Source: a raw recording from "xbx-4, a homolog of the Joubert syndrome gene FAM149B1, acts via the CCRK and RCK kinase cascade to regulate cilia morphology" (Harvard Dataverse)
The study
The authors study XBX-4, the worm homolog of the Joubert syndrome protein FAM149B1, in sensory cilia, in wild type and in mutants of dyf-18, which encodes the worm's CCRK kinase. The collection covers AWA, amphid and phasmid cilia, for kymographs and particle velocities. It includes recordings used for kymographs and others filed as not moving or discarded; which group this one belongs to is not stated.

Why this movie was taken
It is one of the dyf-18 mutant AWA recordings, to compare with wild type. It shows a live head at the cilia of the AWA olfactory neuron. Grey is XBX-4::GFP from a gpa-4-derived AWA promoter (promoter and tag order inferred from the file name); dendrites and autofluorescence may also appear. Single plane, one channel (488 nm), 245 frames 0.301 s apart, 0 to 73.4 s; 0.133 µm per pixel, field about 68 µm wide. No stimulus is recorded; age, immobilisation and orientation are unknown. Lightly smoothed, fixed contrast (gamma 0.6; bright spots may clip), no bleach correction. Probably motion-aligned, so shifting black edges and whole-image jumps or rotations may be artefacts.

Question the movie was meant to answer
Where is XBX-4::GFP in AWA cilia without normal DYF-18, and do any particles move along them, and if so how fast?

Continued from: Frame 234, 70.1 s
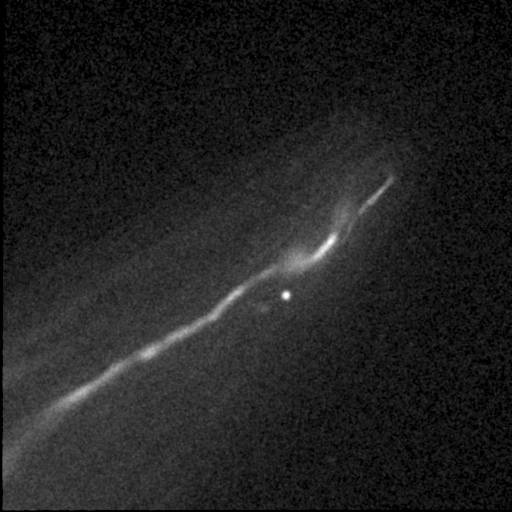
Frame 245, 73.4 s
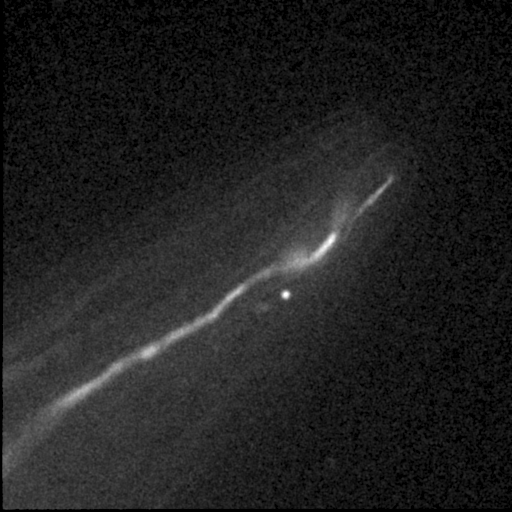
XBX-4 ends the recording in the same pools, with no visible net transfer between the dendrite, its thickened anterior end and the presumed cilium. The thread beside the thickened segment dims slightly, with no XBX-4 front leaving along it. A brighter peak in the outer half of the line around 72 s lasts one frame and lies at the bright site that has been there since the start, so it is a flicker of a fixed feature rather than an IFT particle. The tip neither extends nor accumulates XBX-4, and the dendrite patch remains in place.

Overall, XBX-4 still occupies the dendrite and probably a cilium without normal DYF-18. Followed at full rate through the recording, the distal line shows stationary bright sites and no track that can be followed outward or inward. The thread shows only a weak rearward bias, spread over about 0.5 to 1.5 µm/s, too faint to give a velocity. Regular, bright IFT-like particles are therefore unlikely in this line, but faint or rare ones could be hidden in the steady pool.

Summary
The AWA neuron detects odours through a cilium at the tip of its dendrite, normally supplied by kinesin-2 and dynein. CCRK (DYF-18) restricts ciliary length and promotes AWA branching in other work (PMC9391949). Here, in the dyf-18 mutant, XBX-4::GFP fills the dendrite, concentrates near its anterior end and marks a thin distal line about 6 to 7 µm long, probably a cilium. This arrangement persists from 0 to 73.4 s. From 0 to 53.9 s the line slowly halves in brightness while the dendrite and its thickened end more than double. Between about 54.2 and 55.7 s this reverses abruptly, and then the slow trend resumes. The unattached spot follows the line throughout, so this is focal drift and a sudden refocus, not XBX-4 redistributing. A faint thread extends the line rearward at nearly constant brightness until 47 s, weakens until 54 s and returns. It runs about 1 µm beside the thickened segment rather than into its end. Shared shifts of 0.1 to 0.2 µm (40.9 to 51.1 s), including the spot, are head motion or alignment. The clearest dendritic patch stays in place, and the ciliary tip neither extends nor accumulates XBX-4.

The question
Partly. XBX-4 occupies the dendrite and its thickened end, and probably a cilium, so normal DYF-18 is not strictly required for it to get there. No base or axoneme marker confirms the boundaries. At full rate, the line shows bright sites fixed for the whole recording (at its proximal end and about 2 and 3.5 µm beyond) and no track that can be followed, so I can give no velocity; the peaks near 42 and 72 s are these fixed sites. The thread has only a weak rearward bias. Outward-moving particles carrying a fifth of the line's signal about every 3 s would have been detected; fainter or rarer ones would not. Loss of DYF-18 does not abolish XBX-4 movement in general: another dyf-18 recording in this set shows XBX-4 moving outward at about 0.7 µm/s along the cilium. Two wild-type recordings show a branched XBX-4 arbor, unlike the few processes here, but one mutant worm in one plane cannot measure that difference.

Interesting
1. A blurred bulge lies several micrometres behind the end of the bright anterior segment. It could be the ciliary base, making the bright segment proximal cilium with concentrated XBX-4; alternatively, both are dendrite. Confidence is low, though another dyf-18 recording also has a swelling followed by a smooth, bright cilium. Co-imaging a transition-zone marker such as MKS-5 and a basal-body marker would decide.

2. Two processes lie ahead of the bright segment. A broad, out-of-focus band rises from its end, while the thread and distal line pass along its flank. The band could be the cilium leaving the focal plane, a branch or expanded membrane. The line could be a branch from near the base, an elongated cilium looping back from the nose, the opposite AWA, or a straight channel cilium of ASI, where the gpa-4 promoter is also active (PMC8377519). The separate courses are fairly certain, the identities are not. In another dyf-18 worm a similar detached line carries XBX-4 rearward at about 1.3 µm/s, so the direction of travel depends on which end is the base. Z-stacks with a membrane marker in a single labelled AWA would test this.

3. The proximal dendrite holds a persistent XBX-4 patch for 73 s. It could be a swelling or an anchored pool; its immobility is well supported, though exchange within it would be invisible. Photobleaching it beside a soluble red volume marker would separate these, and comparison with wild type would show whether DYF-18 matters.

